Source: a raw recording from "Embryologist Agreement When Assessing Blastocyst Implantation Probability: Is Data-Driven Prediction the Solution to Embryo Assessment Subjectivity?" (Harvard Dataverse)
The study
Embryologists and a model graded time-lapse videos of human IVF embryos for implantation probability. There are no treatment or control groups. Grades and outcomes are not given with this movie.

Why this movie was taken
It is one recording of many, collected as material for grading and not chosen for any event, so it may be uneventful. It shows one living human embryo in a round culture microwell of a time-lapse incubator (EmbryoScope-type, inferred). Grey is label-free transmitted light at one focal plane, with no fluorescent marker; the large ring is the well wall. There are 477 frames, about 15.0 min apart, from 0.7 to 119.6 h on the instrument's clock (zero not stated; inferred: insemination). Frame 100 = 25.5 h, 200 = 50.5 h, 300 = 75.3 h, 400 = 100.4 h. Pixel size is not recorded. No stimulus is recorded; insemination method and culture conditions are unknown. The 647 source frames were resampled to even steps by nearest frame; a later part with no embryo in view was cut. The compressed video was shrunk from 500 to 360 px, corner labels blanked, one fixed linear contrast applied, without registration. Abrupt whole-field changes of position, focus or brightness are probably instrumental.

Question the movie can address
What visible changes does this embryo undergo during culture, and when?

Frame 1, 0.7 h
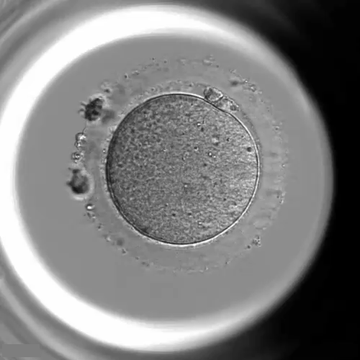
A single human egg, at or just after insemination, sits at the start of the path that could turn it into a blastocyst. It is enclosed by the zona pellucida, the glycoprotein coat that limits sperm entry and later holds the cleaving cells together. In human embryos generally, sperm entry sets off calcium oscillations, meiosis II finishes with release of a second polar body, and two pronuclei form and then break down at the first mitosis, at about a day. Early divisions run on maternal stores; the embryonic genome takes over mainly around the 4- to 8-cell stage, before compaction and cavity formation. The recording can time whichever of these steps this embryo achieves.

At 0.7 h the egg is one round cell nearly filling the zona, with almost no perivitelline space and evenly granular cytoplasm. No pronuclei are visible, as expected this early. Two adjoining vesicular bodies press into the egg surface; they are probably a fragmented first polar body, since a second is normally released a few hours after sperm entry. Only scattered cumulus cells and debris cling to the zona, so the egg has been largely stripped, which would fit ICSI but does not prove it. Fertilization cannot yet be confirmed.

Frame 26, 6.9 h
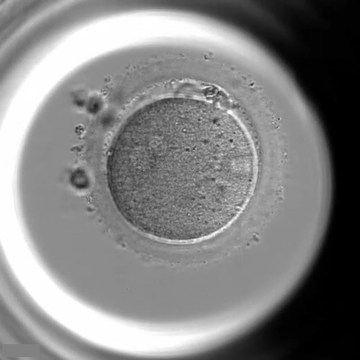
The egg has very probably been activated and has resumed meiosis II. A clear, smooth body appears beside the fragmented first polar body, distinct by 2.7 h and larger by 3.7 h, then stays there. Its timing and position fit the second polar body, which in human eggs is normally pinched off near the meiotic spindle within a few hours of sperm entry. Another first-polar-body fragment moving into focus is a weaker alternative.

The egg also draws back slightly from the zona, opening a perivitelline space that is widest around the polar bodies. Cortical contraction and fluid loss after activation, with cortical granule exocytosis, could explain this. The granularity of the cytoplasm fluctuates without a lasting trend, so no general reorganization can be read from it. A small paler zone near the cortex away from the polar bodies, present from about 2 h, and a faint rounded patch on the other side by 6.9 h are local exceptions. The patch may be an assembling pronucleus, but it has no clear outline, so two-pronuclear fertilization remains unproven.

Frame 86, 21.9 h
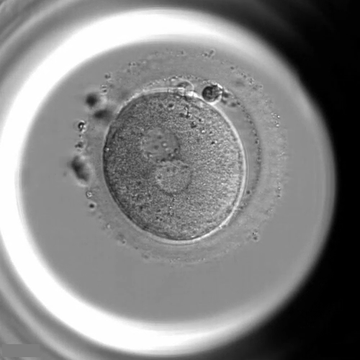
Fertilization is now well supported: the zygote has built two pronuclei, normally one maternal and one paternal, although the movie cannot say which is which. Both can be made out by 9.4 h near the cortex, so the faint patch at 6.9 h was probably one assembling. They abut by 11.9 h, enlarge until about 16.9 h, and shift inward while the axis of the pair turns. In human zygotes, microtubules and dynein draw pronuclei together, while nuclear import swells them during DNA replication.

The dark dots inside are nucleolar precursor bodies. By 21.9 h those in the deeper pronucleus lie mostly toward its partner, while the other's remain more scattered. Such clustering, known to accompany chromatin gathering at the interface, may prepare for the first mitosis. Both envelopes are still intact.

The zygote shrinks further from the zona, opening a wide perivitelline space on one flank. The presumed second polar body becomes a cluster of small vesicles, probably by fragmentation.

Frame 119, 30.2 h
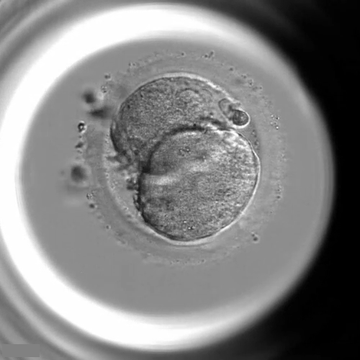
The zygote has completed its first mitosis: both pronuclei are still present at 27.4 h, gone by 27.7 h, and two blastomeres lie within the zona at 30.2 h, about 2.5 h later. Before breakdown the pair turns again, and the pronucleus whose nucleolar precursor bodies were scattered now holds most of them near its partner, consistent with chromatin gathering at the interface.

CDK1 activation probably disassembled the envelopes and nucleolar precursors, leaving uniformly granular cytoplasm from 27.7 h. The spindle is not visible. The surface beside the polar bodies is slightly flattened by 28.7 h and clearly indented by 29.9 h, probably as the furrow begins there. An actomyosin ring normally drives such a furrow, and here it separates the cells within about 15 minutes.

The blastomeres overlap, so their relative sizes are uncertain. Small blebs or fragments line the cleft opposite the polar bodies, probably shed or still-ruffled cortex from cytokinesis. Faint rounded outlines in the upper cell may be re-forming nuclei, but this is not secure.

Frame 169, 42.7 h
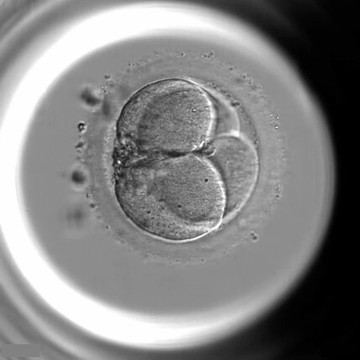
The embryo has completed its second round of cleavage, and the two blastomeres divide almost together: both are still whole at 42.2 h, the upper has split by 42.4 h and the lower by 42.7 h. The two-cell stage therefore lasted about 12 h. In human embryos, this interval includes DNA replication and relies largely on maternal stores. Cleavage partitions the cytoplasm without cell growth, so the daughters are smaller.

The first cytokinesis is slow to settle. The ragged cleft gathers into a rounded granular lobe by about 31 h, which has broken up into fragments by about 32.4 h as the blastomeres press flat against each other. The fragments then spread along the cleft. A faint, smooth nuclear region is discernible in each cell from about 32-34 h, although the outlines are too weak to exclude multinucleation. The lower one is still faintly visible at 40.9 h and lost by 41.2 h, fitting envelope breakdown about 1.5 h before division. No nuclei are clear at 42.7 h, perhaps because the new ones are still re-forming.

The fragments occupy a tighter patch after division, probably through rearrangement among the daughters; resorption is possible but unproven.

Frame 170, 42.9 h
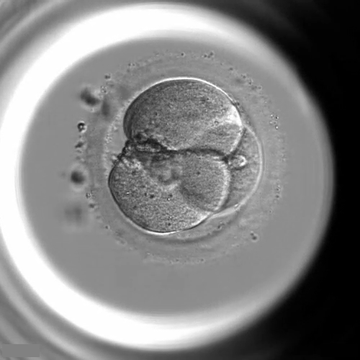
The four-cell embryo is rearranging rather than dividing again. Within about 15 minutes the two pairs of blastomeres slide past each other and turn inside the zona: the upper pair moves toward the end of the cleft where the presumed polar-body remnant lies, while the lower pair shifts toward the fragment-bearing flank and lifts, opening perivitelline space beneath it. The zona and its attached debris stay put, so the cells themselves moved, although some tilt through the focal plane may exaggerate the change in their outlines.

So soon after cytokinesis, this is probably mechanical settling. Mitotic rounding relaxes, cortical tension falls, and daughters spread on one another toward a compact packing, often tetrahedral in human embryos. A sudden slip of the whole group is an alternative. The fragments travel with the cleft, so they probably adhere to the blastomeres. The vesicle-like body that becomes clearer at the opposite end of the cleft is probably the polar-body remnant, which had drifted from the outer junction across the upper blastomere. A small rounded feature in the lower overlap could be a re-forming nucleus or an underlying fragment.

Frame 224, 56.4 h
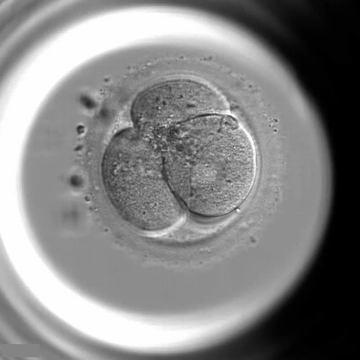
The embryo spends this interval in interphase at the four-cell stage: no blastomere visibly divides, nearly 14 h after four cells were first seen. In human embryos this cycle commonly lasts about half a day, covering DNA replication and the approach to major embryonic genome activation, so the delay is not clearly abnormal.

The rearrangement is finished by 45.2 h, and the packing then holds. Three blastomeres are outlined; the fourth probably lies beneath them, as in a tetrahedron, and a short line crossing the right-hand cell from 49.7 h may be an underlying cell border. That cell shows a smooth rounded patch, faint at first and clear by 54.2–56.4 h, probably its interphase nucleus excluding granular organelles. Its neighbours' nuclei are not secure.

Fragments collect where the cells meet, probably held there by adhesion and packing. Contacts broaden only modestly and the outlines stay distinct, so compaction has not begun.

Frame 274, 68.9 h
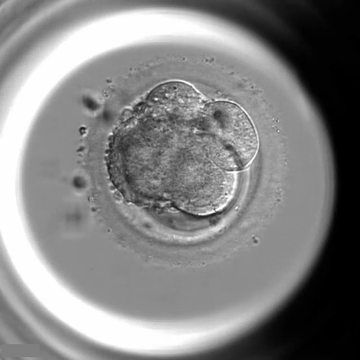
The embryo has entered its third cleavage round, asynchronously and with an irregular cortex. The left-hand blastomere goes first: its surface becomes jagged at 57.6 h, and by 58.1-58.4 h two outlines occupy its place, most simply read as a division about 15 h after four cells appeared. The right-hand blastomere lags by some four hours. Its interphase nucleus is still visible at 58.4 h and indistinct by about 59.2 h, fitting envelope breakdown, and it splits into two smaller, overlapping daughters between 61.9 and 62.1 h.

The left-hand cells do not settle. Their margin becomes increasingly beaded with blebs or fragments, and the borders between them fade into one broad granular mass. Unstable actomyosin after division probably contributes, but I cannot tell fully separated daughters from partly failed cytokinesis. A smaller rounded cell or lobe bulges from the top at 64.9 h, perhaps from another division. Overlap prevents a secure total count.

By 68.9 h the lower right-hand daughter lies partly over the mass, which draws away from the zona below. Its outer edge still bulges and a smooth nuclear region is visible in it at 68.6 h, so overlap and temporary spreading explain the lost borders better than compaction.

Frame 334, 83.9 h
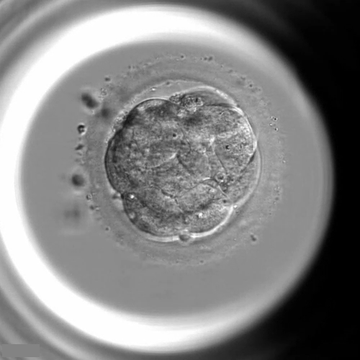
The embryo is cleaving into more, smaller cells, and by 83.9 h these are flattening against one another. The granular mass opens into distinct rounded blastomeres between 72.4 and 73.9 h, two of them bulging into the lower perivitelline space, so at least part of it was already separate cells. By 75-76 h the cells regroup into one mass with one large cell beside it. That right-hand cell gives way to smaller profiles between 77.4 and 78.4 h, probably by division, while another small rounded cell emerges beside it.

A large smooth profile still dominates the centre until 81.9 h; from 82.4 h fine borders appear across that area, angular and clear by 83.4-83.9 h. A large blastomere probably divided there, although rearrangement through the focal plane could contribute. Roughly ten cells are plausible, but overlap prevents a secure count.

The beaded left margin smooths, while fragments remain in clefts; resorption or displacement could explain this. Straighter contacts suggest rising E-cadherin adhesion and cortical tension, but the scalloped outline and visible borders argue against full compaction. No cavity is evident.

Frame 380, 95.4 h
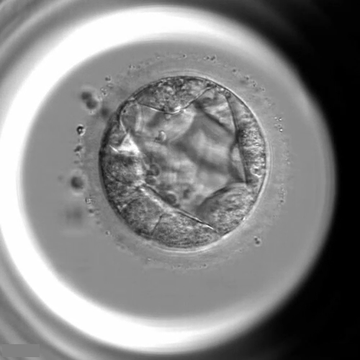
The embryo has become a blastocyst: an outer epithelium now encloses a large fluid-filled cavity. Contacts tighten and the outline smooths by 85.9 h, but blastomeres bulge again from 86.4 h, so compaction was brief or incomplete in this plane. Small clear spaces open between cells by about 88 h, surrounding a rounded cell near the centre, and merge into a clearer central space by 89.6 h. In mouse embryos, lumen formation likewise begins with fluid gathering between cells, including secreted vesicles, which then coalesces [PMC6912163]. A deep cleft forms between two right-hand cells at 89.6-89.9 h and is gone by 91.6 h, perhaps as neighbours re-adhered and sealed the surface. The cavity then expands quickly, and by 95.4 h the embryo fills the former perivitelline space.

In mammalian embryos, Na⁺/K⁺-ATPase drives ions inward, water follows partly through aquaporins, and tight junctions retain the fluid. The resulting pressure probably stretches the outer cells, as right-flank cells flatten into a thin trophectoderm-like layer by 93.4 h. The thicker lower-left and upper groups could include inner cell mass, but neither is secure. Rounded bodies within the cavity may be fragments or out-of-focus cells.

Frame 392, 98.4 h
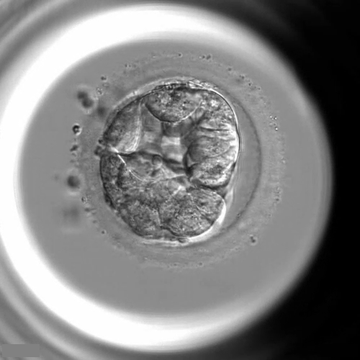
The blastocyst expands until 97.4 h, then collapses abruptly: it is still inflated at 97.6 h, and 15 minutes later its cross-section has fallen by about a third. As the cavity grew, cells at the top and upper left flattened into thin sheets, consistent with trophectoderm stretched by fluid pressure. On the right flank, a long flattened cell gives way to shorter, rounded profiles by 97.1 h, perhaps through division.

By 97.9 h most of the cavity is gone, the cells are plump again, and a wide gap separates their right flank from the zona. That speed favours fluid escaping between cells over slow reabsorption. In mouse blastocysts, mitotic rounding under high tension can break the epithelial seal; the right-flank rounding half an hour earlier fits that, but the leak itself is not visible. Small bodies now sit at the left margin, possibly extruded fragments.

By 98.4 h the outline is smoother and the remaining cavity clearer. This could be early resealing or only rearrangement of the collapsed wall. The thick lower-left group remains only a candidate inner cell mass.

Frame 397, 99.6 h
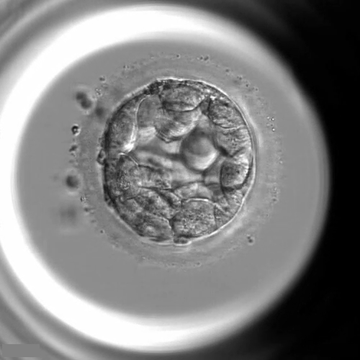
The blastocyst re-inflates, almost refilling the zona about two hours after its collapse. Recovery is not steady: the cavity narrows again at 98.6 h as surrounding cells bulge inward, so leakage or contraction probably outlasted the initial collapse. From 98.9 h the cavity opens, the outline rounds up, and the gap beside the right flank shrinks until it is nearly closed at 99.6 h. Sustained refilling implies that the epithelium has resealed well enough for ion-driven water entry to outpace leakage.

The large upper cell rounds up by 98.9 h, then smaller profiles occupy its place at 99.1 h, one protruding into the cavity and broadening by 99.6 h. This probably reflects division, though movement through focus could mimic it. A smooth rounded body emerges in the cavity from 98.9 h and appears larger later; it may be a cell bulging from another wall or a fluid-filled vesicle. Many wall cells remain plump, and the inner cell mass is still not secure.

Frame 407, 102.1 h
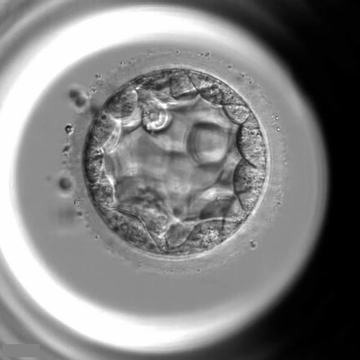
The blastocyst now expands steadily without another collapse, so its epithelium is probably sealed well enough for ion-driven water entry to exceed leakage. Its cross-section grows by about a third, and the zona thins as the embryo presses against it, with the outer debris ring moving out only slightly.

The lower-left group changes most: from 100.4 h the cavity opens into it, and its cells spread into a wall layer, weakening it as a candidate inner cell mass. A blurred granular clump remains beside that wall and could be inner cells lying out of focus. Wall cells still bulge inward between their junctions, so the trophectoderm is not yet uniformly thin.

The long upper-left wall cell gives way to shorter, rounded profiles between 101.6 and 102.1 h, probably by division. The upper protruding cell rounds up and shows a vacuole-like ring by 102.1 h. The smooth body becomes squarish, favouring a wall cell held by neighbours in another plane over a free vesicle.

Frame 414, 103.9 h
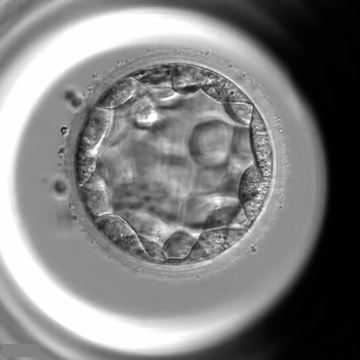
The blastocyst keeps inflating without collapse, so fluid entry still outpaces leakage. Its cross-section grows by roughly 15%, while debris on the outer zona moves out less, showing that the coat continues to thin under the embryo's pressure.

The trophectoderm stretches unevenly. An upper right-flank cell that bulged into the cavity flattens into a thin strip by 103.4 h, while its lower neighbour stays domed. At the lower left, the inward-projecting borders draw back between 102.6 and 103.1 h, leaving distinct wall cells and a small dome at the bottom. Cavity pressure probably stretches the cells between their junctions, with differences in cortical stiffness or cell-cycle stage as possible causes of the unevenness.

The granular clump becomes broader and fainter from 103.1 h. It may be spreading, or the expanding wall may be carrying it out of focus, so the inner cell mass remains unidentified. The upper protruding cell loses its ring and becomes a small refractile body, so a lasting vacuole is unlikely; shrinkage, degeneration or tilt could explain this.

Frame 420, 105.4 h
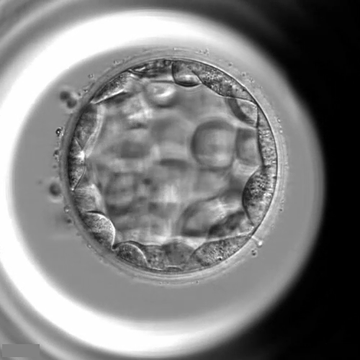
The blastocyst keeps expanding, its cross-section growing by about 14%, so fluid entry still outpaces leakage. The zona thins further, and the upper-left wall cell and small bottom dome flatten, probably stretched by cavity pressure.

The lower-left wall rearranges while staying sealed. One cell there rounds inward at 104.6 h, and by 104.9 h it stands as a dome separated by a cleft from its lower neighbour. A border between the two was already present at 103.9-104.4 h, so this is probably two existing wall cells changing shape and sliding apart as the wall stretches; an earlier division may have formed the pair, but none is seen in this interval.

The granular clump resolves into several rounded outlines by 105.1-105.4 h. These could be inner cells or far-wall trophectoderm seen face-on, leaving the inner cell mass unidentified.

A fine strand has entered the zona beside a lower-right cell junction. A short line is present in the inner zona there from the start of this interval, reaches further out at 105.1 h, and at 105.4 h crosses the coat and ends in a small bright bead outside. Its fixed position and outward growth favour a trophectoderm projection using a narrow channel over adhering debris, though its cellular origin is not yet shown.

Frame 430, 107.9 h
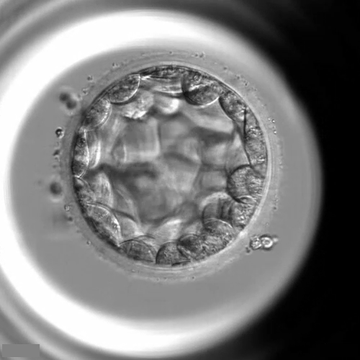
The blastocyst pushes living material through a narrow opening in the zona, then loses most of it and partly deflates. It first goes on expanding, by about a tenth, to 106.6-106.9 h. Over the same time the bead outside swells into a smooth, stalked bulb by 105.9 h and a long lobe by 106.6 h, with granular contents near the pore and clear fluid at the tip. It is therefore probably a trophectoderm projection, with cavity pressure forcing cytoplasm or part of a cell outward. The channel's origin is unknown; natural thinning or an ICSI track are possibilities.

The lobe rounds up and fills with vesicles by 107.1 h, then shrinks to small vesicles by 107.9 h, suggesting degeneration, perhaps with some retraction. A rounded cell with dark inclusions bulges inward beside the pore from 106.6 h. This is not hatching of the whole embryo.

The blastocyst begins to shrink by 107.1 h and loses about a fifth of its peak cross-section by 107.9 h; wall cells become plump and the zona thickens, showing elastic recoil. Its fastest shrinkage, from 107.1 to 107.4 h, coincides with the lobe's collapse, so the pore region is a plausible leak site, but no leak is visible. The squarish body becomes angular, supporting a wall cell. The inner cell mass remains unidentified.

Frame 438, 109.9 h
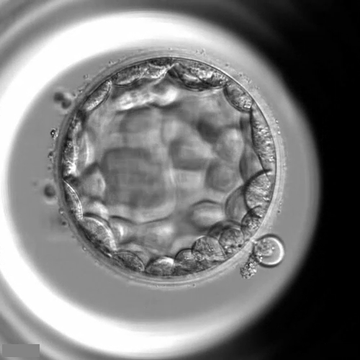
The blastocyst re-inflates and pushes a second projection through the same narrow zona opening. After little change to 108.1 h, it widens steadily, gaining roughly 20% in cross-section by 109.9 h as the zona thins again. Fluid entry therefore outpaces leakage once more, so the wall has probably resealed, or the pore is plugged by cells.

The first lobe's vesicular remnants stay at the pore without regrowing. A smooth new bulb appears beside them by 109.6 h and is larger at 109.9 h, with granular contents inside a clear rim. This resembles a bleb filled with cytoplasm and fluid, probably driven out of a trophectoderm cell by cavity pressure; whole-embryo hatching has not begun.

Upper wall cells flatten, while those near the pore stay domed. The dark ridge across the cavity disappears by 108.6 h, and a broad squarish patch sharpens there, probably a far-wall trophectoderm cell spreading face-on. The granular upper clump flattens into a band with its neighbour, but the inner cell mass remains unidentified.

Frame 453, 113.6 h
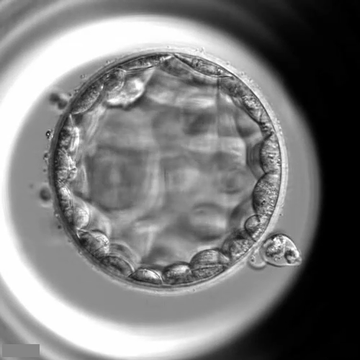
The blastocyst inflates further without collapse, while material outside the zona pore breaks down. Its cross-section grows by about 14%, nearly all of it by 111.1 h, and the zona thins further. From then on it holds almost steady, so fluid entry and leakage are probably close to balance and the epithelium around the pore is still sealed.

The second projection follows the first. Vesicles appear inside the smooth bulb by 110.6 h, and from 111.6 h it holds a refractile vesicular core within a clear envelope, suggesting loss of cell integrity. The first lobe's granular remnants stay attached: they hang from the bulb as a thin tail at 110.9-111.1 h and cling to its outer tip until at least 113.4 h. Clear blebs form at the pore itself, one growing distinct by 113.6 h, probably fresh cytoplasm under pressure. No whole cells are seen leaving, so hatching has not begun.

On the right flank, a stretched trophectoderm cell gives way to domed profiles by 113.1 h, probably through rounding or division. The granular upper band shortens into a compact clump against the upper-left wall, strengthening it as a small inner cell mass candidate, though degenerating cells remain possible.

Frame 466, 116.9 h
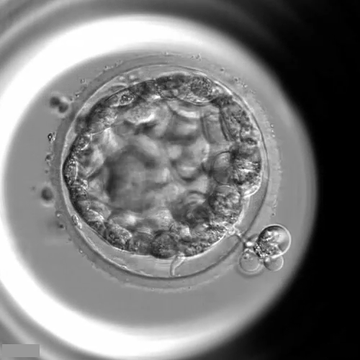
The blastocyst inflates to its greatest size so far, then collapses. Until 115.9 h its cross-section gains roughly 12% as fluid entry outpaces leakage. It then deflates in two steps: it is already smaller by 116.1 h and down by about a sixth at 116.6 h, with plumper wall cells near the pore, and by 116.9 h it has lost roughly 40% of its peak cross-section. The trophectoderm thickens throughout, the zona recoils and thickens, and perivitelline space reopens. A slow loss followed by an abrupt one again favours fluid escape, here through a seal that weakens and then gives way. The pore region is a plausible leak site, but no leak is visible.

A taut thread now joins the embryo to the material outside the pore, strongly supporting its origin as a trophectoderm projection. A second strand spans the gap at the bottom, probably a cell process still anchored to the zona. Outside, the fresh bleb elongates by 114.6 h, and by 116.9 h several smooth vesicles surround a granular core: continued blebbing and breakdown, not hatching. The upper-left clump persists, but its identity as inner cell mass remains uncertain.

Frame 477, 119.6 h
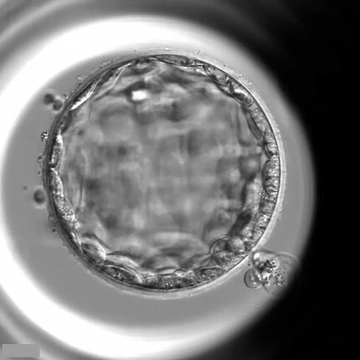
The blastocyst re-inflates steadily after its largest collapse, ending the recording expanded but unhatched. Its cross-section grows by roughly half in 2.7 h: the gap to the zona is nearly closed by 117.4 h, then the coat thins as the embryo presses outward. This implies rapid resealing, with ion-driven water entry outpacing leakage; whole cells or cell processes may plug the pore.

Trophectoderm near the pore thins last. Right-flank cells remain thick, with a granular cell bulging into the cavity at 117.9 h, then mostly flatten by 118.6–119.6 h, probably under pressure. The thread and lower strand vanish from view as the gap closes, so their fate is unknown.

Outside, vesicles round up together at 118.1 h, then separate into pale, thin-walled blebs and granular debris, suggesting continued breakdown. The upper-left wall is now thin strips without a compact clump, weakening it as an inner cell mass candidate; blurred material below the top wall could be inner or far-wall cells.

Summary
A fertilized human egg divides its stored cytoplasm into smaller cells, which then build a sealed, fluid-pumping epithelium. Here, a presumed second polar body appeared by 2.7 h and two pronuclei by 9.4 h. They disappeared between 27.4 and 27.7 h, with two cells present by 30.2 h and four by 42.7 h. The third cleavage round began asynchronously, apparently in one blastomere at 57.6-58.4 h and in another at 62.1 h, with a blebbing cortex. Cells flattened together by 83.9–85.9 h, but compaction was brief or incomplete. Clear spaces opened between cells by about 88 h and a central one by 89.6 h, giving a blastocyst by 95.4 h.

Ion-driven water entry, known from other mammalian embryos, probably inflated the cavity, stretching trophectoderm and thinning the zona. The blastocyst collapsed by 97.9 h, partly deflated from 107.1 h, and collapsed most strongly by 116.9 h, refilling each time, so its epithelium could evidently reseal. From 105.4 h it pushed living projections through a narrow zona opening, where they broke down. It ended expanded but unhatched at 119.6 h.

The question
The movie answers the question clearly for the main stages and partly for the details. Pronuclear breakdown (27.4–27.7 h), two cells (30.2 h), four cells (42.7 h), the blastocyst (95.4 h), its collapses (97.9, 116.9 h) and its final expanded, unhatched state (119.6 h) are directly visible. The projection crosses the zona at 105.4 h and grows to 106.6 h.

Overlap in one focal plane prevents secure cell counts after about 58 h and an exact compaction time. No inner cell mass was securely identified, because each candidate spread, blurred or thinned. Without a molecular marker, pumping, leakage and resealing are inferred from shape, and implantation potential cannot be judged.

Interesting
1. Collapse may have several triggers. The first preceded any visible projection and followed rounding, perhaps division, of a wall cell; a probable wall-cell division at 101.6–102.1 h caused no collapse; the fastest part of the second deflation coincided with breakdown of the extruded lobe. Mitotic rounding, weak junctions or the pore could break the seal. The collapses are certain; their cause is not. Three-dimensional imaging of junctions and chromosomes with a fluorescent tracer in the cavity, in donated embryos, could locate leaks.

2. Trophectoderm extruded through a narrow zona opening and degenerated. The thread at 116.9 h makes this origin likely. Pressure could force out blebs, or cells could actively protrude; the opening could be an ICSI track. Insemination records, membrane and viability dyes, and pressure or actomyosin manipulation would help distinguish these.

3. Third cleavage was uneven: the first blastomere to divide turned jagged at 57.6 h and its side of the embryo stayed beaded, with faded borders, until 68.9 h, while another divided cleanly at 62.1 h. This could reflect delayed or failed cytokinesis, or chromosome errors; blebbing is clear, failure speculative. Nuclear and membrane imaging with single-cell ploidy analysis in comparable embryos could test it.

